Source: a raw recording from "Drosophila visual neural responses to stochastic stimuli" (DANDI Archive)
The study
The authors image neurons of the motion-detection circuit in the optic lobe of living fruit flies during visual stimulation. They alter ion channel expression in single cell types to ask how the timing of inputs to the direction-selective T4 and T5 cells relates to the speed tuning of motion detection.

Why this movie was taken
It is one of many recordings of cell-type responses, here from a female control fly with no manipulation listed (Mi1_GC6f). Mi1 neurons, excitatory medulla inputs to T4, are imaged with GCaMP6f (brighter when calcium rises) by two-photon microscopy at 930 nm. One grayscale panel. The clip, an excerpt of a longer recording, runs 0 to 59.69 s in 195 frames, each averaging 4 raw frames (about 0.31 s apart, assuming the stated 13 Hz; the series header says 3 Hz, taken to be an error), so faster changes are blurred. The stimulus shown and its timing are not stored; the scale is not recorded. Stored frames appear already motion-corrected, and 157 raw frames were moved back further, so black margins and jumps may remain. Stripes or uniform flicker are probably stray stimulus light. Contrast is fixed; the clip was not chosen for its content and may be uneventful.

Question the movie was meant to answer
How does calcium in Mi1 neurons vary over time in a control fly during a visual-stimulus session, and where in the field?

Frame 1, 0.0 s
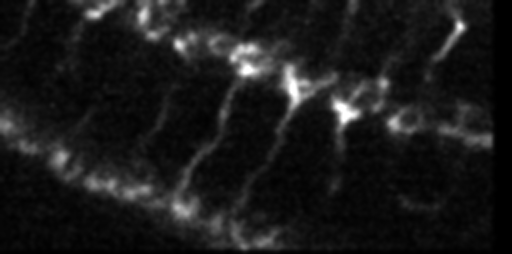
Mi1 neurons carry the brightness-increment (ON) signal through the fly's medulla, with one cell serving each retinotopic column. From other work, photoreceptors drive L1, whose glutamate inhibits Mi1. Light turning on quiets L1 and so releases Mi1, which depolarizes mostly in a graded way, admits calcium and excites T4 dendrites in layer M10 with acetylcholine. T4 compares Mi1 with inputs of different timing from neighbouring columns, so the speed of Mi1's response helps set motion tuning. This control fly shows that signal with ion channel expression left unmanipulated.

The neurons here form two bands of arbors joined by thin neurites, several of which can be followed between the bands. The band with looped, claw-like branches is probably M5, since other neurites continue beyond it. The opposite band, with nothing labelled past it, is then probably the M9–M10 output terminals.

GCaMP6f is brightest at the main branch points of a few neighbouring columns in the presumed M5 band, while the terminals and linking neurites are dimmer. Higher calcium there is possible, but thicker processes, more indicator or better alignment with the focal plane would look the same. One frame sets only a starting level; activity must show as change within the same arbor.

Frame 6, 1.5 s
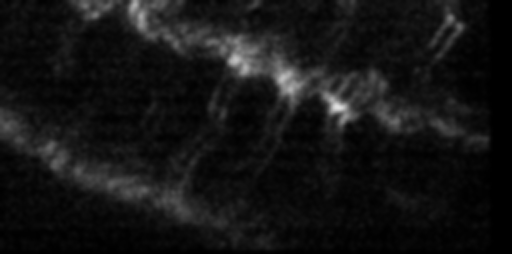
The fly's brain, or the correction applied for its movement, shifts during this interval, so most of the late fading is not evidence that Mi1 calcium fell. By 1.5 s single neurites between the bands appear as parallel pairs with a similar offset, as does the bright process beyond the presumed M5 band. Mi1 cells could not grow second neurites in a second; the average has combined displaced views of the same cells, spreading their GCaMP6f signal thin. Muscle contraction or struggling probably moves the brain, though misregistration would look the same.

Before the doubling, between 0.3 and 0.9 s, the M5 branch points and presumed M9–M10 terminals already dim modestly, with one branch point partly recovering. Calcium being cleared as Mi1 depolarization subsides could do this, but so could arbors sliding out of focus. Because the dimming is shared across neighbouring columns and both layers, it does not single out a local response in one column.

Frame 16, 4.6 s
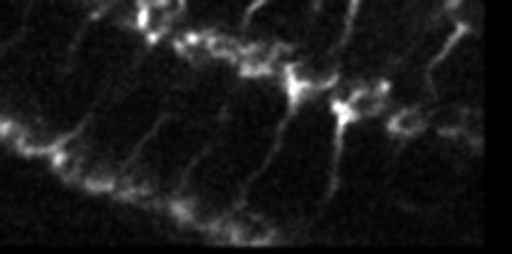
The fly's brain settles back into register after two separate displacements, so each Mi1 column can again be followed as one cell. At 1.8 s the neurites are single but cut at a different level, with one mid-row linking neurite bright along its whole length; they pair again at 2.2 s and merge by 2.5 s. This supports the earlier reading that the doubling was displacement, not structure. The abrupt recovery of the M5 branch points in that last step is mostly refocused GCaMP6f signal, too confounded to count as a calcium rise.

From 2.5 to 4.6 s, with arbor shape nearly constant, two neighbouring M5 branch points and one descending neurite brighten by a quarter to two fifths, and the presumed M9–M10 terminals brighten most, nearly doubling toward the end of the row where a neurite enters them. Mi1 depolarization admitting calcium along the cell could produce this. However, that neurite itself emerges by 3.7 s, while an arc-shaped process between the layers and the M5 arbors at the opposite end of the row fade by 4.6 s. Columns viewing different parts of the stimulus could diverge this way, but a slight tilt or depth drift of the tissue probably contributes.

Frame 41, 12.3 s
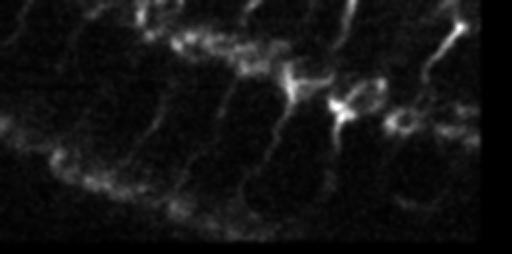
Mi1 neurons hold a raised GCaMP6f signal for about five seconds and then lose it, in both layers, which is the first good candidate for a shared calcium rise and fall. At 4.9 s and again at 6.5 s both prominent branch points, the mid-row M5 arbors and the presumed M9–M10 terminals brighten together, and they stay high, with brief dips, until about 9 s. Between 6.5 and 12.3 s the terminals then lose roughly half their signal, the mid-row arbors and the first branch point lose a third to two fifths, and the second branch point only about a fifth. Mi1 cells depolarizing under ON drive, then repolarizing as it ends, could do this. The image stays about equally sharp throughout, so blur is not the cause.

Tilt or depth drift still adds to the picture. The arc-shaped process and the far-end M5 arbors, faded at 4.6 s, are back at 4.9 s, vanish at 5.5 s and flicker several more times, ending bright as the terminals dim. A neurite outside M5 at the opposite end of the row is clear from 5.8 to 11.1 s and nearly gone by 12.3 s, as a process crossing the focal plane would be. Because some structures brighten as others dim, uniform bleaching cannot be the whole cause.

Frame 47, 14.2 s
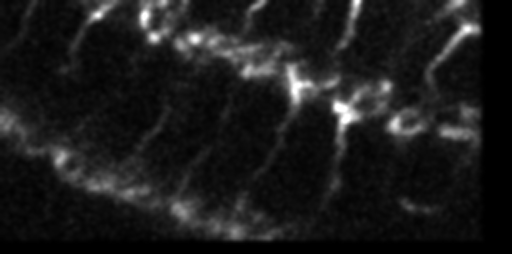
Mi1 neurons brighten together at the end of this interval, about ten seconds after their previous shared rise. The presumed M9–M10 terminals are still dim at 13.2 s, recover slightly by 13.8 s and brighten clearly at 14.2 s. In that last step the M5 arbors along the row and the first branch point also gain a quarter to two fifths in GCaMP6f signal, while the second branch point barely gains. Released from L1 inhibition by an ON stimulus, Mi1 cells could depolarize together and admit calcium in dendrites and terminals alike. One frame cannot show whether this lasts: a smaller shared flare at 12.6 s, in both branch points and the terminals, had gone by 12.9 s. Diffuse background rises by about half at 14.2 s too, so stray light or out-of-focus fluorescence may inflate the gain.

Movement through the focal plane still contributes. The outer neurite that had nearly vanished at 12.3 s returns by 13.5 s, before the shared brightening, and the arc-shaped process brightens with the rest at 14.2 s. A neurite between the layers loses its upper stretch in that step. The terminals' recovery shows that their earlier dimming was reversible, which argues against bleaching as its main cause.

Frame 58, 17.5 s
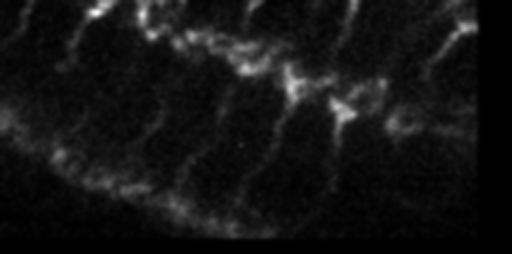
The Mi1 columns dip, regain all of the brightness of 14.2 s, and then dim together in both layers. Their GCaMP6f signal drops at 14.8 s but by 15.4 s both prominent branch points, the mid-row M5 arbors and the presumed M9–M10 terminals match or exceed their 14.2 s level. Between 15.4 and 17.2 s all of them lose a similar share, about a third, a uniformity that fits calcium being cleared as ON drive ends. The high phase again began about ten seconds after the previous one, so Mi1 cells could be following a repeating light sequence, but no stimulus record is available to test this. GCaMP6f can fall within a few hundred milliseconds, fast enough for this decline.

Focal drift remains a rival. The arc-shaped process almost vanishes at 14.8 s, returns at 15.4 s, weakens by 16.0 s and flickers afterwards, and the neighbouring far-end M5 arbors fade strongly. Arbors also look smeared at 16.3 s, suggesting brain movement. The mid-row linking neurite regains its upper stretch and stays bright as its own arbor dims, and the outer neurite at the opposite end also stays bright, so a change of plane accompanies the fall.

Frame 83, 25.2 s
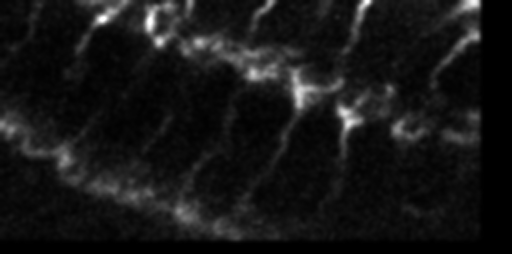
Mi1 neurons stay mostly dim here and then brighten together at 24.9 s, again about ten seconds after the previous shared high phase began. In that step both prominent branch points, the mid-row M5 arbors and the presumed M9–M10 terminals gain a third to two thirds in GCaMP6f signal; part of it is lost by 25.2 s. Renewed ON drive depolarizing neighbouring columns could do this. Diffuse background rises as well, and the arc-shaped process and the outer neurites brighten in the same frame, so focus or stray light contributes.

Two smaller shared flashes come earlier, at 18.2 and 18.8 s, with a dip between them. The branch points, mid-row M5 arbors and terminals gain roughly a fifth to two fifths in each, and the second is over by 19.1 s. As the Mi1 signal falls, the arc and outermost far-end arbor appear and stay bright to about 21.5 s, so tissue tilt or depth drift overlaps any calcium decline. The arc thus does not follow the shared signal, which weakens the earlier inference from their matching dips.

At 22.5–22.8 s the first branch point brightens while the second, already dim from 22.2 s, stays low until 24.9 s. Columns viewing different light could diverge this way, but the focal plane is still changing: a mid-row linking neurite nearly vanishes at 21.5 s and returns.

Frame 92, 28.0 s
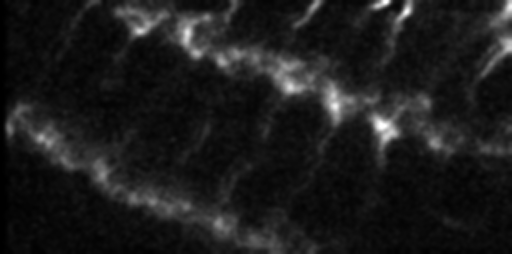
The fly's brain, or the correction applied for its motion, shifts abruptly here, interrupting a modest fluctuation in Mi1 signal. Both branch points and the presumed M9–M10 terminals regain GCaMP6f signal at 25.5 s, then weaken by 26.5 s while the main arbor shapes hold. Mi1 cells repolarizing as ON drive declines, with calcium being cleared, could do this, but the outermost far-end arbor fades too, so depth drift may contribute.

The deep dimming at 27.1 s is not evidence of lower calcium: from 26.8 s the arbors smear and the outer neurites pair, as in the displacement at 1.5 s. The cells are single and sharp again at 27.4 s, with branch points and terminals back near their 26 s level, so no lasting fall occurred. They double once more at 27.7 s, when the field jumps along the row.

At 28.0 s the image is still blurred and one outer neurite is still paired, although the branch points and terminals are brighter than at 26.5 s. Both descending neurites have lost much of their visible length and the looped far-end claw has changed form. Residual displacement explains this well, perhaps with a change in depth or tilt, so the brightening cannot be assigned to calcium.

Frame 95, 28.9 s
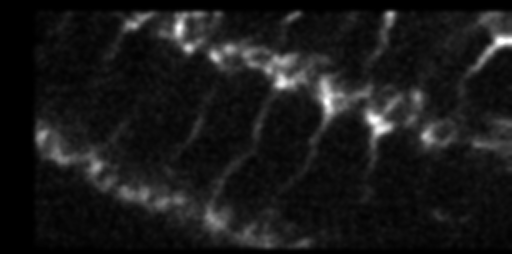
The Mi1 columns come back into a sharper view as the fly's brain settles, and their signal then rises in both layers. Between 28.0 and 28.3 s both prominent branch points regain their descending neurites and the far-end M5 claws open into loops again. GCaMP6f signal is lower at 28.3 s in M5 and in the presumed M9–M10 terminals alike, together with the diffuse background. This supports the view that the lost neurites and altered claw at 28.0 s were a temporary displacement with residual smearing.

From 28.3 to 28.9 s, with the cells resolved, the branch points and mid-row M5 arbors gain about a fifth to a quarter and the terminals up to three fifths. ON drive depolarizing neighbouring Mi1 cells could do this. However, the registration jumps at 28.6 s, background rises in the same step and the neurite below the first branch point fades at its lower end, so a changed plane and stray or out-of-focus light probably add to the gain.

One mid-row neurite can now be followed almost without a break from its M5 arbor to a terminal swelling, consistent with one columnar cell linking the layers. The terminals resolve into clumps, probably endings of neighbouring columns.

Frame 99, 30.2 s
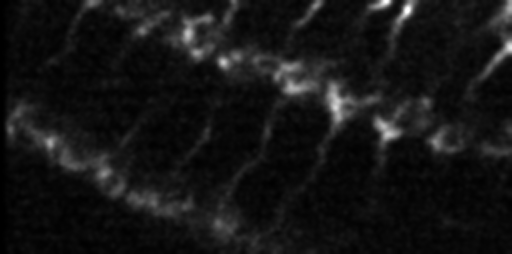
The Mi1 columns lose GCaMP6f signal in both layers, a possible calcium fall that renewed brain movement then obscures. In the single step to 29.2 s, while the arbors are still sharp, both prominent branch points and the mid-row M5 arbors lose about a sixth to a quarter and the mid-row terminal swelling loses two fifths. At 29.5 s all of them recover slightly and by a similar amount. Mi1 repolarization, with calcium being cleared, could produce this shared drop; the registration also jumps in that step, so a change in plane could contribute.

At 29.8 s the arbors smear and the neurite below the second branch point splits, so the deeper dimming there is again displacement. By 30.2 s the cells are sharp, yet both branch points and the swelling remain dimmer than at 28.9 s, which keeps a real fall plausible. However, the first column's neurite now reaches almost to the terminals while the second's has shortened, and the first claw's side branches change from frame to frame. The plane is probably cutting these arbors differently.

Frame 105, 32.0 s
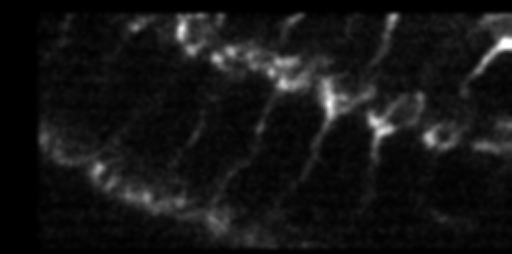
Mi1 neurons dim to 30.8 s and then regain GCaMP6f signal in both layers by 32.0 s, though a moving brain makes the cause uncertain. Both prominent branch points dim by 30.8 s as their descending neurites shorten. From there the first gains about a third and the second about three quarters by 32.0 s, the mid-row M5 arbors a third, and the presumed M9–M10 terminals a half, some of them already by 31.1 s. A shared Mi1 depolarization admitting calcium would do this, and overall sharpness changes little.

Tilt contributes as well. The far-end M5 claw and the bright process beyond M5 gain signal at 31.1 s, ahead of the first branch point; the arc-shaped process emerges in the same step, suggesting that this end of the tissue tilted into the focal plane. The second column's neurite reappears along much of its length at 31.4 s.

By 32.0 s the second column's claw resolves into a nearly closed loop, more likely refocused structure than new growth. Terminals missing at the end of the row have been shifted out of view by motion correction.

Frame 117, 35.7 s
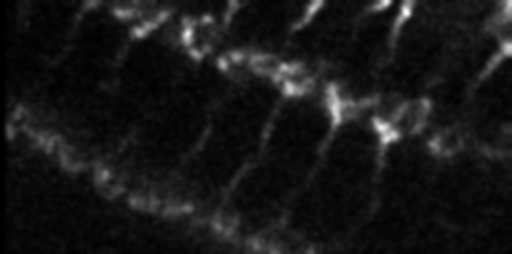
Mi1 neurons give two brief shared brightenings here, at 33.8–34.2 s and at 35.4 s, on top of a slow tilt of the tissue. In the first, both prominent branch points gain about a third in GCaMP6f signal and the presumed M9–M10 terminals rise by about two fifths in the same step; most of it is gone by 34.5–34.8 s. In the second, the second branch point, the mid-row M5 arbors and the terminals below them rise again, then ease at 35.7 s. Mi1 cells depolarized together by renewed ON drive could do this, and the first of these comes about nine seconds after the shared rise at 24.9 s.

The columns also change in opposite directions along the row, which fits tissue tilting through the focal plane. As the arc-shaped process becomes clear between 33.2 and 34.5 s, a mid-row linking neurite loses its upper stretch. By 35.7 s that neurite is whole again, while the arc, the far-end M5 claw and the outermost arbor have faded.

The second column's claw breaks into fragments after 32.0 s and is nearly closed again at 35.7 s, supporting the view that its loop is stable structure coming in and out of focus. Terminals missing at the end of the row return to view through registration shifts, not activation.

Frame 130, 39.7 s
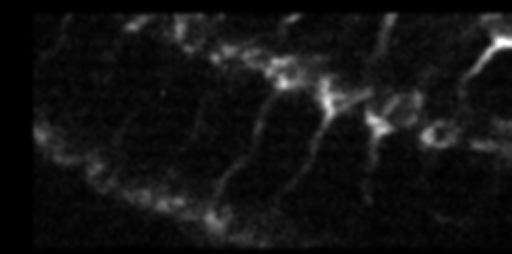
The Mi1 columns stay fairly bright until 38.2 s and then dim together within two frames, while the tissue also drifts and reveals more of one cell's anatomy. Between 38.2 and 38.8 s both prominent branch points, the mid-row M5 arbors and the presumed M9–M10 terminals lose about a quarter or more of their GCaMP6f signal, with the arbors still sharp. The branch points largely recover at 39.1 s, but several terminals stay low. Mi1 repolarization, with calcium being cleared, could produce the shared drop. However, the arc-shaped process and the outer neurites dim in the same frames and diffuse background falls, so depth drift or less stray light may share in it.

Next to the second branch point, a small M5 claw that was a partial loop at 35.7 s is a nearly closed ring by 37.5 s and stays so. At 37.5 and 39.1 s a thin process continues from the outer neurite almost to this ring, then fades again. This is consistent with one Mi1 neurite entering M5 from the outer layers, supporting the earlier layer assignment.

By 39.7 s the second branch point and its descending neurite have weakened again, while the outer neurite leading toward the ring brightens at its thick end and the mid-row linking neurite regains its upper stretch. Such opposing changes favour tilt in that last step.

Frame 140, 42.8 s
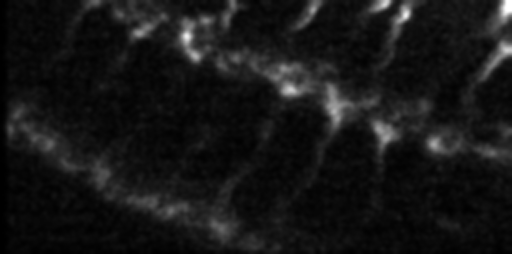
Mi1 neurons give two brief shared brightenings, at 40.0 and 40.6 s, before settling into a dim phase. In each, both prominent branch points and parts of the presumed M9–M10 terminals brighten, with the mid-row M5 arbors gaining only slightly; the signal dips between them at 40.3 s, and by 40.9 s most of it has gone. ON drive depolarizing neighbouring Mi1 cells together could do this, but the mid-row linking neurite thins along its upper stretch at 40.6 s as others emerge between the layers, so a changing focal plane probably contributes. The branch points and terminals stay weak at 41.8–42.2 s while that neurite becomes continuous again.

At 40.3 s the outer process curves down almost to the small M5 ring, then shortens again, a second sign that it may enter that column.

At 42.5 s the outer neurites split into parallel strands and the arbors smear, so the dimming there is displacement, as at 1.5 s. By 42.8 s the neurites are single but the second column's claw has lost its loop, which again points to brain movement, not calcium loss. The registration shift also brings more bright outer neurites into view along the row; they are newly included anatomy, not activated cells, and support the view that Mi1 processes continue outward beyond M5.

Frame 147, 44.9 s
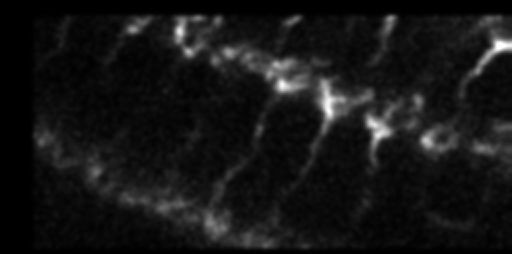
The Mi1 columns around the two prominent branch points give a strong candidate for a calcium rise, and it includes the terminals beneath them. The tissue dims and blurs in both layers from 43.4 to 44.0 s, so that dip is probably largely movement. At 44.3 s the first branch point and its descending neurite are clearly brighter; the second branch point and the mid-row M5 arbors follow at 44.6 s, and all stay bright at 44.9 s. Compared with 43.1 s, when the arbors were already fairly well resolved, the first branch point has gained about half, the second about four fifths and the mid-row M5 arbors a third. ON drive depolarizing these Mi1 cells is plausible.

Below them, the mid-row terminal swelling gains about a third and its neighbour more than doubles, so the rise extends from M5 to the presumed M9–M10 endings of the same part of the row. Terminals farther along the row, and the M5 arbors above them, only keep their earlier level. Mi1 cells viewing a local ON stimulus could produce this pattern, but so could tilt that brings one end of the row into focus: the second column's claw reopens and the arc-shaped process returns by 44.9 s. Outer neurites lost along the row edge are cut off by registration, not silenced.

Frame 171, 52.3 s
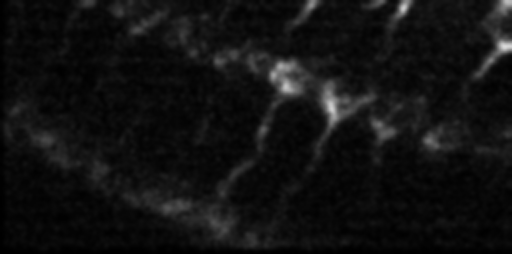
The Mi1 columns hold a raised signal for about five seconds, to 49.2 s, and then dim abruptly as the focal plane changes. Both prominent branch points, the mid-row M5 arbors and the terminal swelling below them peak near 45.2 s, dip at 46.2 s, peak again at 47.1–47.7 s when more of the presumed M9–M10 terminals join, and are still bright at 49.2 s. ON drive admitting calcium along each cell could explain this plateau. Its second peak is confounded, because the mid-row linking neurite roughly doubles in brightness as the M5 arbors at the opposite end of the row fade, a sign of tilt.

The main fall comes in one step, between 49.2 and 49.5 s. The branch points lose about a third and the terminal swelling two fifths, while the mid-row arbor barely dims and its linking neurite stays bright; the M5 loop at the opposite end and the far-end arbors fade in the same step and the loop is nearly gone soon after. Mi1 repolarization may contribute, but a new plane explains these unequal changes better. From 49.8 to 52.3 s the second column fades much further than the first, and the arc stays faint. The mid-row arbor and its neurite stay distinct through 51.1 s, so bleaching or uniform silencing fits poorly.

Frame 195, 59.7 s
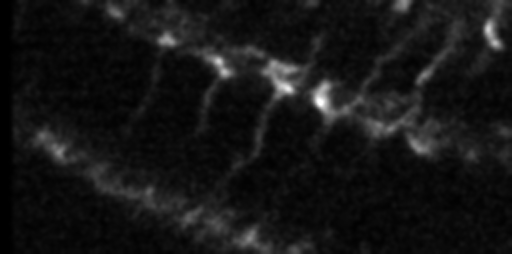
The Mi1 columns brighten together again before the brain shifts to a different plane. After a dim 52.6–53.8 s, both prominent branch points, the mid-row M5 arbors and the presumed M9–M10 terminals gain GCaMP6f signal at 54.5 s, about ten seconds after the rise at 44.3 s, but lose it by 55.1 s. A longer shared rise builds from 56.9 s, is greatest in the second branch point and the terminals at 57.8 s, and has eased by 58.5 s. ON drive depolarizing several columns could do this. A third brightening at 56.0 s comes with a rise in diffuse background, so stray light or out-of-focus fluorescence may inflate it.

An outer neurite gradually emerges above the outer tip of the second column's claw, probably as tissue drifts in depth. At 59.7 s the plane changes abruptly: two outer neurites run into M5, one joining the side branch of the first branch point, the other reaching the outer tip of the second column's claw, where the emerging neurite had appeared. The first column's descending neurite shrinks to a stub, and two linking neurites sharpen toward the opposite end. These continuities are the best support yet for Mi1 neurites entering M5 from outer layers. The final brightness pattern cannot be read as calcium; several shared rises remain plausible, but none is secure without stimulus timing.

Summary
Mi1 neurons relay brightness increments to T4, one cell per column. From other work, light-on quiets L1, relieving inhibition so that Mi1 depolarizes, admits calcium and excites T4 in M10; Mi1 calcium has been imaged in M1, M5 and M9/10 (PMC6845231). Here neurites link branched arbors, probably M5, to presumed M9–M10 terminals.

GCaMP6f was usually strongest at a few M5 branch points. It rose in both layers about every ten seconds: the clearest high phases were 4.6–9, 14.2–16 and 44.3–49.2 s, with shorter or less even ones at 24.9–28.9, 33.8–38.2 and 54.5–57.8 s. Brief flashes at 18.2, 18.8, 40.0 and 40.6 s fell outside them.

Brain movement or its correction doubled neurites near 1.5, 2.2, 27, 27.7, 29.8 and 42.5 s, and drift made processes vanish and return. The plane changed at 49.5 s and more strongly at 59.7 s, when two outer neurites entered M5, one joining the first branch point's side branch and the other the second column's claw.

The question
Mi1 calcium probably varied here in a cycle of about ten seconds, high for roughly five seconds and low for five. The best-fitting period was 10.25 s for branch points, mid-row M5 arbors and terminals together, beyond what random slow fluctuation usually gives, and absent from the arc-shaped process and outer neurites, from image sharpness and from registration shifts. Two other control flies show a similar period, so a repeating stimulus is the likely cause, though its timing is not stored.

The cycle was strongest at the second branch point and the mid-row terminal swelling, weaker and less regular elsewhere. The largest single rise was 43.1–45.2 s, in the branch points and the terminals beneath them but not farther along the row. Changing focus prevents a reliable map or true response sizes; the abrupt fall at 49.5 s, for example, came with a new plane. Without stimulus timing, ON responses and their kinetics cannot be established.

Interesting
1. The ten-second cycle suggests that Mi1 followed alternating stimulus and rest periods. Confidence is moderate: it matches two other controls, but only six cycles were seen and the plane drifted. Aligning the whole recording to the stimulus log would test it.

2. The terminals sometimes changed more than M5. From 6.5 to 12.3 s they lost roughly half their signal while the second branch point lost a fifth. This could mean compartment-specific calcium entry or clearance, but thin terminals drifting in depth could look the same. Confidence is low. Volumetric imaging with a calcium-insensitive red reference and timed flashes would test it.

3. An arc-shaped process lies between M5 and the terminals at one end of the row. It could be an unusual Mi1 branch or another labelled cell. Its brightness did not share the ten-second cycle, so it mostly reports focus. I am confident that it recurs, but not of its identity. A depth stack or sparse labelling of single cells would resolve it.

